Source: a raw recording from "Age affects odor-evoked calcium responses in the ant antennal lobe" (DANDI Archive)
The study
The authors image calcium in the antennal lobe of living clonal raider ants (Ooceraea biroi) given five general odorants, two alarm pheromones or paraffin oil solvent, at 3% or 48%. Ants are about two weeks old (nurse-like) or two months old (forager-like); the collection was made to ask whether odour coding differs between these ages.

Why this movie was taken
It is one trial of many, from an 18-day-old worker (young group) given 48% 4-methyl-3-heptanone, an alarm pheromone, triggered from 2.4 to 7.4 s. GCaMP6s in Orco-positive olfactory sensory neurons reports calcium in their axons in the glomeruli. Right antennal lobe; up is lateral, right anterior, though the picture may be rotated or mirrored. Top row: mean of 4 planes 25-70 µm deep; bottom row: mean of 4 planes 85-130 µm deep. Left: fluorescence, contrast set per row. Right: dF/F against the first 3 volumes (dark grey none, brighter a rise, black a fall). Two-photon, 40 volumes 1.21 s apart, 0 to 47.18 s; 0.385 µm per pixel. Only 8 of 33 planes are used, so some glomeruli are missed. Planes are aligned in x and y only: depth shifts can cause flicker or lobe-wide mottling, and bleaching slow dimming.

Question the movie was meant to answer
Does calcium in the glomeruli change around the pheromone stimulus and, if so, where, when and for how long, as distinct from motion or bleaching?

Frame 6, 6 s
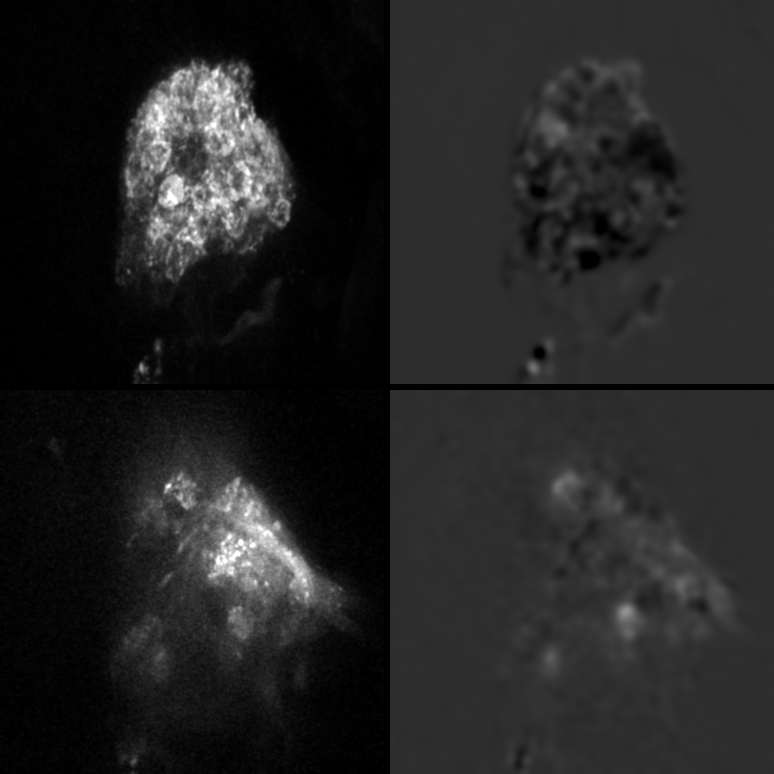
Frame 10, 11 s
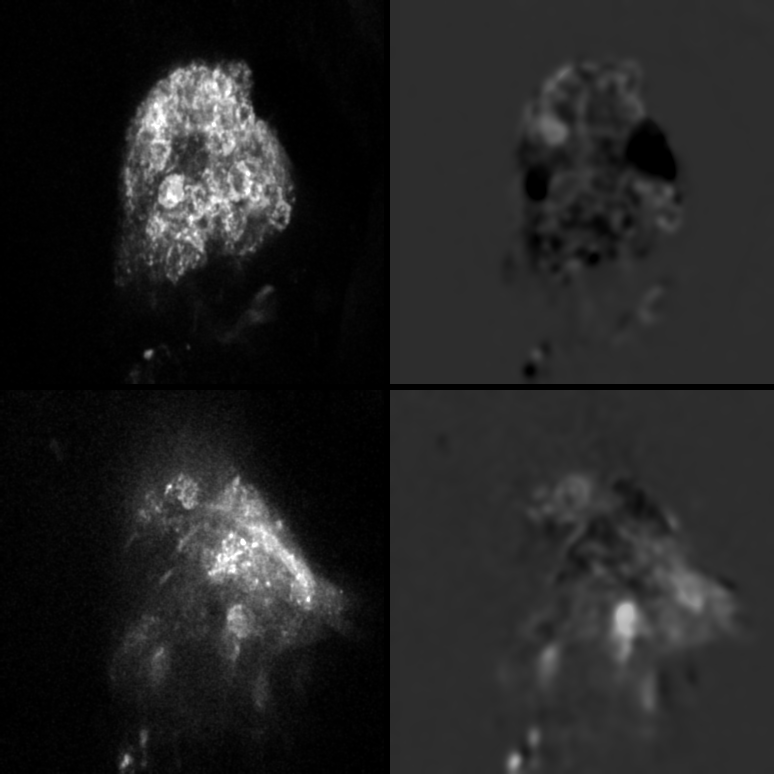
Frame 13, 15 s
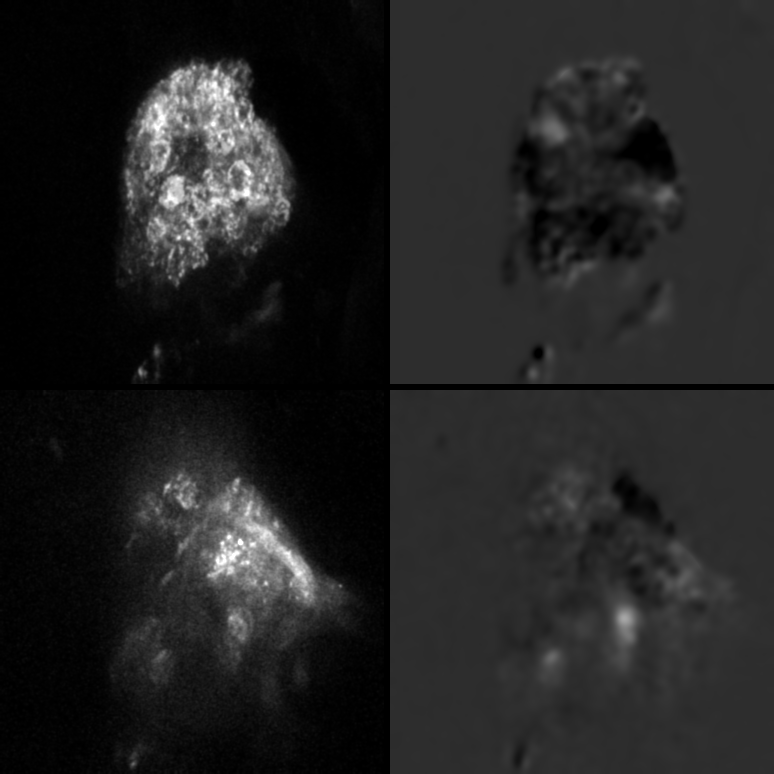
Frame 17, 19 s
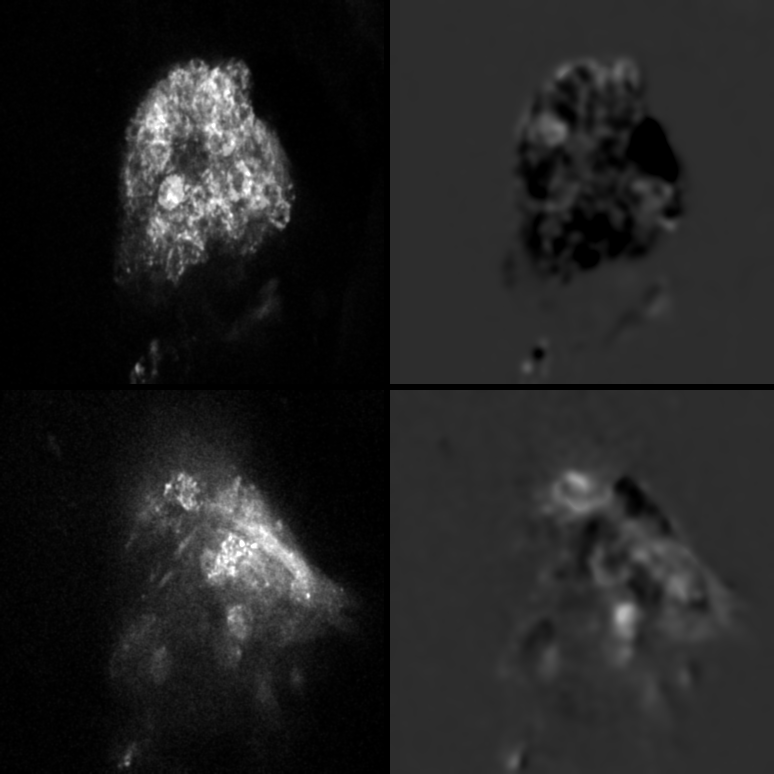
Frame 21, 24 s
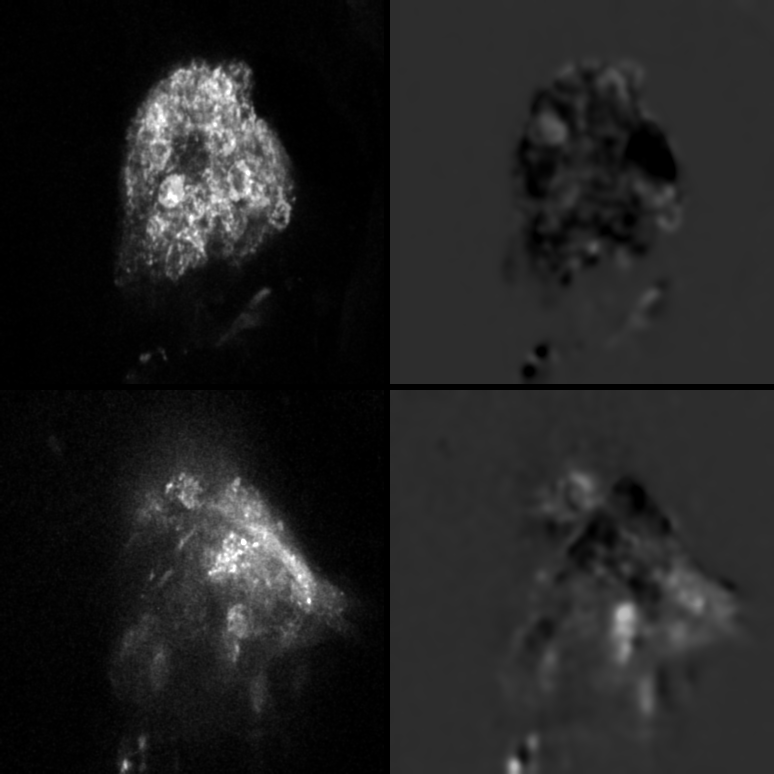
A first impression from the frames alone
Sustained, sharply bounded fall in one shoulder territory during and long after the pheromone, while a few glomeruli rise. Seen: a compact dark territory forms at about 5 s, strengthens from 7 to 11 s and outlasts the trigger by more than 10 s. It is deepest near 19 s (nearly 40% below rest in the notes, against about 10% for the whole lobe), and it stays sharply bounded while the mottling around it changes from volume to volume. The notes say a second pheromone trial in this ant repeats it and that 3-hexanone does not lower the shoulder around its pulse. Established: odours can suppress the basal firing of insect olfactory neurons, and GABAergic interneurons can inhibit sensory terminals presynaptically. Inference: the alarm pheromone may lower tonic calcium in one glomerulus or a small cluster, so its code could be bidirectional rather than only a sparse set of activated glomeruli. Being at the lobe edge makes it vulnerable to displacement.

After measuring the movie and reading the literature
Alarm scent dims one patch of ant brain
In one of three young ants, two of two recordings with an alarm scent showed the same small patch of the smell centre losing about a third of its fluorescence for tens of seconds, but whether the scent caused this, and whether it is a true fall in calcium, is untested.

Sensory axons in the ant antennal lobe end in glomeruli, and this study reads odour codes mainly as glomeruli that brighten. In one of three ants given the alarm pheromone, in two of two trials, one patch does the opposite. The tests that would settle the cause (paraffin oil, a calcium-insensitive reporter, depth correction) could not be run, and two other ants did not clearly show it.

In the main movie a region of about 266 um2, the size of one glomerulus, dims on the anterior-lateral shoulder. Its core falls gradually to about 40% below rest at 19 s, while its ring loses 10% or less. It recovers partly, to -21%. No other patch falls nearly as far, and the boundary is a few micrometres wide. In a second trial, with the brain 22 pixels lower in the field, the same patch falls as much but hardly recovers.

Three artefacts were weighed. Bleaching by brightness fails: equally bright patches fall 8% on average and 24% at most, against 37%. Sideways movement fails: fine texture stays, and local shifts are about 0.2 pixel and do not repeat between trials. A repeatable depth shift remains possible. Each picture averages four planes over 45 um, so a glomerulus moving between sampled depths could dim, and the rest of the lobe also shows a pattern that repeats between pheromone trials (r 0.7). Eight of 33 planes were used. Smoothing and colour scaling sharpened the black patch, but the fall is present in the fluorescence itself.

The odour link is incomplete. Some decline occurs before or at odour arrival in all three recordings of this ant, and late in the 3-hexanone trial the patch is 25% down, below equally bright patches at 14%. Against a purely spontaneous decline, pheromone and 3-hexanone trials separate from volume 5, when the activated glomerulus begins to rise. But 3-hexanone activates most of the lobe and could mask a fall. The patch is only modestly brighter than its surroundings beforehand, so tonic activity is plausible rather than shown.

My best reading, at about 55%, is a pheromone-evoked fall in sensory-terminal calcium in this ant. Whether receptors were inhibited or terminals suppressed is untested.

The source text reports only rises to alarm pheromone and a very small negative deflection to propionic acid; its figures were not seen. The nearest known results are calcium decreases in carpenter-ant projection neurons and fly sensory glomeruli. What would be new is a long fall in ant sensory axons with an alarm pheromone. All three repeats in every ant, solvent trials and the full depth stack would decide it.

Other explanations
(1) Stereotyped pheromone-evoked depth shift of the brain, about 20%. For: edge position; large jumps remove the shoulder first; lobe-wide pattern repeats after odour arrival (r 0.7); edge moves outward in the main dip; planes averaged. Against: texture kept, ring steady, no repeatable in-plane shift, fall far beyond any other patch, seen from two field positions 22 px apart. Depth itself is untested. (2) Recording-onset settling, spontaneous decline or faster bleaching peculiar to this glomerulus, about 20%. For: decline starts at volumes 2-4 also with 3-hexanone; late 3-hexanone level -0.25; repeat hardly recovers. Against: brightness-matched patches do not do it; main trial recovers from -0.40 to -0.21 under continued illumination; from volume 5 the pheromone trials separate from 3-hexanone. (3) Not specific: 3-hexanone may hide a similar fall under its broad activation and scattered light. This is compatible with the best explanation or rival 2. About 5% for airflow, valve or other causes.

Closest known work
NEAREST: PMC2841603 (passages opened): Camponotus fellah ants, 12% of odour responses were calcium decreases, slower than excitation. Same: bidirectional odour maps in an ant lobe. Differs: projection neurons, general aliphatic odours, 1 s pulses. PMC5676773 (passages opened): Drosophila sensory neurons whose basal firing and glomerular GCaMP signal fall to inhibitory odours. Same cell type and sign; different animal and odour, and prolonged falls not seen in the passages read. LEFT AS NEW, if real: a prolonged pheromone-associated fall in ant sensory axons, in one ant. Also: PMC11265976 (opened; same data, rises and a tiny propionic-acid dip); PMC6957311 (passages opened; chloride-sensor inhibition maps in fly antennal lobe); PMC9940637 (passages opened; ant basiconic neurons are spontaneously active, so a fall is possible); PMC5473913 (passages opened; nothing relevant). The 2023 core-glomerulus paper (tried as PMC10334690) was not in the collection.

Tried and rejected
An unaligned ROI in rec_16045252 gave a weaker fall and no map correlation outside the shoulder; rejected after finding the recording sits 22 px lower. The impression that the fall clearly precedes the activated glomerulus was dropped, because the volume 2-4 decline is shared with 3-hexanone. In-plane drift rejected. Brightness-dependent bleaching rejected. Saturation negligible, 0.05% of pixels. A smaller falling patch on the opposite side repeats in both pheromone trials but also reaches -0.3 in the 3-hexanone trial, so it is not claimed.

